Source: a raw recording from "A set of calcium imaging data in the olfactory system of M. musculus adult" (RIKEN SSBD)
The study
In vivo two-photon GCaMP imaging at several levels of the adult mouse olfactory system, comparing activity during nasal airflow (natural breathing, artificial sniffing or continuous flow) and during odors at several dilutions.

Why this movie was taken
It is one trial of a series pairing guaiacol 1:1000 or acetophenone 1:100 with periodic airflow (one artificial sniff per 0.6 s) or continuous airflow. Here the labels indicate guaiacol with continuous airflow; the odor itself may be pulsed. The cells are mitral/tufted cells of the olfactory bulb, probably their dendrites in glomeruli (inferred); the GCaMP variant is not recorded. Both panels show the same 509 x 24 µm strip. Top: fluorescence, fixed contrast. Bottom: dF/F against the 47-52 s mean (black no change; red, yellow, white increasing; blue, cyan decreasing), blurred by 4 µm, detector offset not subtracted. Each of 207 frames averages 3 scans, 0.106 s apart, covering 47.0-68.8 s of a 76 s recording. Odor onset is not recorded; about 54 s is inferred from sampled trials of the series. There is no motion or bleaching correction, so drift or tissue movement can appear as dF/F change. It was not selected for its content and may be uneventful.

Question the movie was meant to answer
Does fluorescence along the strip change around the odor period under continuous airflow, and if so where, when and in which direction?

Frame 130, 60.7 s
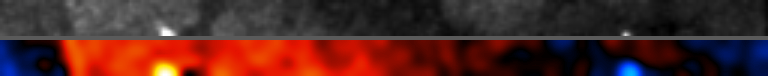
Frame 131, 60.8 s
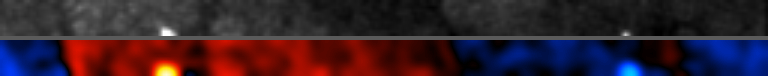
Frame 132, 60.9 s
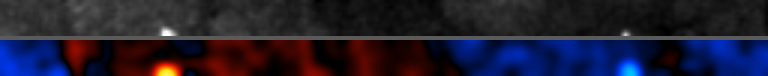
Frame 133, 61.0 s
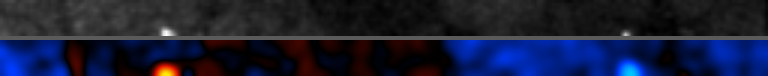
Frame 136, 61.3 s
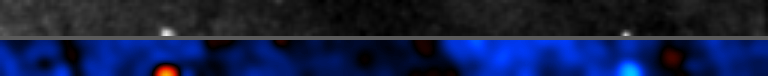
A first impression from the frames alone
Depth and duration of post-odor suppression do not scale with how strongly each territory was excited. Seen: the leading territory responds less than the near-side patch, yet it dips first and deepest (about 20%) and is back near baseline by 64-65 s. The near-side patch dips later and less (about 17%) but is still about 10% low at 68.8 s. The neuropil beyond the dim gap pulses about as hard as the near-side patch but dips less, with a lasting step at the gap. The small end patch answers mainly the first pulse, yet dips about 15%. Established: activity-dependent after-effects such as afterhyperpolarization or acidification of GCaMP usually grow with the preceding calcium load. Inference: each glomerulus probably has its own off-process, such as lost ongoing sensory drive, feedback or lateral inhibition, or darkening by dilated overlying vessels. The notes report the unequal recovery but do not use the missing scaling to separate causes.

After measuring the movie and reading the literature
After-odor dips only partly track response strength
When an odor stops, neighbouring patches of the mouse smell centre fall below their resting brightness by amounts only partly predicted by how strongly the odor excited them, and one patch dipped after one odor in 3 of 3 trials but stayed raised after another in 3 of 3.

The tests needed for cause are missing: no calcium-insensitive label, vessel or glutamate signal, interleaved odors or second mouse. What follows is description.

After the last odor pulse, fluorescence in this strip of olfactory bulb falls below its pre-odor level, and territories recover differently. In the main movie the leading territory falls 19% by 61.6 s and is back by 64-65 s. The near-side patch falls 18% by 62.5 s and is still 12% low at the end.

The first reader's ranking by raw dF/F is unsafe. With the display black level as zero, the far neuropil dips 38%, more than the near-side patch at 34%. Both end patches bottom before the leading territory, and in guaiacol trial 112 the near-side patch dips deeper than the leading one. The edge near display x 450 and the cyan spot fit a one-pixel shift.

Undershoot divided by odor response, which needs no offset, varies sevenfold across seven territories, and is unequal in 6 of 6 trials. One common load-dependent gain does not predict that. But load matters: absolute dip correlates with response across strip bins in 3 of 3 guaiacol trials (rho 0.57-0.69), and baseline-normalized rho reaches 0.81 in trial 112. In continuous flow the left patch responds and dips more with acetophenone, and the right patch responds and dips mainly with guaiacol, as load predicts. 'Does not scale' should read 'scales only in part'.

The exception is one patch. The near-side patch is below baseline after guaiacol in 3 of 3 trials, including unshifted 112, and above it after acetophenone in 3 of 3, although acetophenone still drives it at 64-77% of the guaiacol level in display units. A slow acetophenone tail could mask an undershoot there, and odor is confounded with probable trial order. The leading territory dips alike with both odors in 4 of 4 continuous-flow trials. An apparent fall during the odor at the left edge is clear only in the two shifted trials and is not relied on.

I infer lost ongoing drive, by adaptation or inhibition, that differs by territory and odor; mechanism is untested. Averaging and blur cannot make dips of seconds, but the pedestal alters depth ranking, the excerpt ends before full recovery, and z-drift is unmeasured.

The record has no paper text, and the probable source was not readable. The nearest paper opened, PMC4585128, reports habituation independent of response intensity; PMC8059884 pairs M/T suppression with reduced glutamate. What remains is a measured new case in one field, chiefly the patch whose after-state changed sign between odors. Interleaved trials in more mice would test it.

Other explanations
These are not mutually exclusive.

Load-dependent after-effect (afterhyperpolarization, GCaMP acidification) with one common gain, as sole cause: about 15%. For: bin correlations in 3 of 3 guaiacol trials; L responds more to acetophenone and dips more in continuous flow (dF 25-27 vs 13-15; dip 15-17 vs 8-10); E barely responds to acetophenone and has at most a brief dip, but responds and dips with guaiacol. Against: N's sign; ratios 7-fold apart in the main movie. A load component with different gain per territory is quite possible.

Slow excitatory tail in N after acetophenone masking the same undershoot: about 40% as the cause of N's sign difference. For: N stays raised for seconds; a bright spot in N stays bright. Against: it does not explain unequal dips after guaiacol. Not separable here.

Trial order or state change in N: about 20% for the sign difference. If file numbers follow acquisition, 105-107 (acetophenone) precede 109-112 (guaiacol). Display units and pedestal also differ between movies. Not testable here.

Motion: about 10% for the main pattern. Shifts are at most 1 native pixel in 109 and 110 and 0 in 106, 107 and 112; the 105 result was cut off and not seen. Shifts tested on N change gray F by -0.03 to +0.03, and N dips -0.20 in unshifted 112. L, M1 and M2 have larger motion ranges (-0.14 to +0.18). Z-drift untested.

Vessel darkening: about 7%. In acetophenone trials N brightens while L and Lead darken, which argues against broad or activity-following darkening. No vessel data.

Residual odor or altered airflow drive in Lead: likely contributes in the 2 periodic trials, where its 0.6 s pulses roughly double after odor (9.1 to 18.3; 13.7 to 24.7). It may speed Lead's return.

Unsubtracted offset: explains M2's apparently small dip, not offset-free ratios or recovery times.

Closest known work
Nearest opened, PMC4585128 (passages): habituation of M/T GCaMP2 glomeruli after a 30 s odor is uniform regardless of initial response intensity and attributed to sensory-neuron adaptation. Same: an after-effect not set by response strength. Differs: it measures later odor responses, not resting fluorescence below baseline. Left as new: unequal undershoot per unit response between territories, and N's odor-dependent sign, in one field.

PMC8059884 (opened): glutamate and calcium in M/T glomeruli are highly concordant; some signals return slowly after offset; suppression is nearly always paired with reduced glutamate. Differs: the suppression window ends 0.5 s after offset; no undershoot-versus-response test in the passages read.

PMC8578712 (opened): suppressive M/T responses survive GABA-B block and vanish with glutamate blockers. Differs: same early window.

PMC4219419 (opened): mitral cells occasionally show off responses; none in tufted cells. Differs: off excitation in cells.

PMC3578271 (opened): juxtaglomerular off and inhibited responses. PMC13116878 (opened): glomerulus-specific basal activity that depends on airflow and sensory input.

PMC3761593 (Patterson 2013, odor afterimage; tried, not available): possibly nearest of all; a lead only. Whole papers were not read.

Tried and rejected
Ranking territories by raw dF/F: rejected, order depends on the pedestal. Motion as main cause of the N dip: disfavoured by registration and unshifted 112. Black-level clipping: M2 clipped pixels rise from 0.3% to about 3% in 109. Gray saturation: at most 1% of pixels in trials read. Pre-odor drift: 0.04 or less per 7 s.

Could averaging, blur or excerpting make this? Three-scan averaging (0.106 s) and 4 µm blur cannot create dips lasting seconds, though blur spreads bright spots into nearby pixels. The pedestal changes depth ranking. The dF/F panel saturates at +150%, so response size came from the gray panel, whose units vary between movies. The clip ends at 68.8 of 76 s, so full recovery of N is unseen. One 24 µm-wide plane cannot reveal z-drift.

Withdrawn: M1 as firm evidence, and left-edge fall during odor as proof of a non-off process.

Not run: per-territory regression over all trials with registered movies, and explicit subtraction of a fitted acetophenone tail in N.

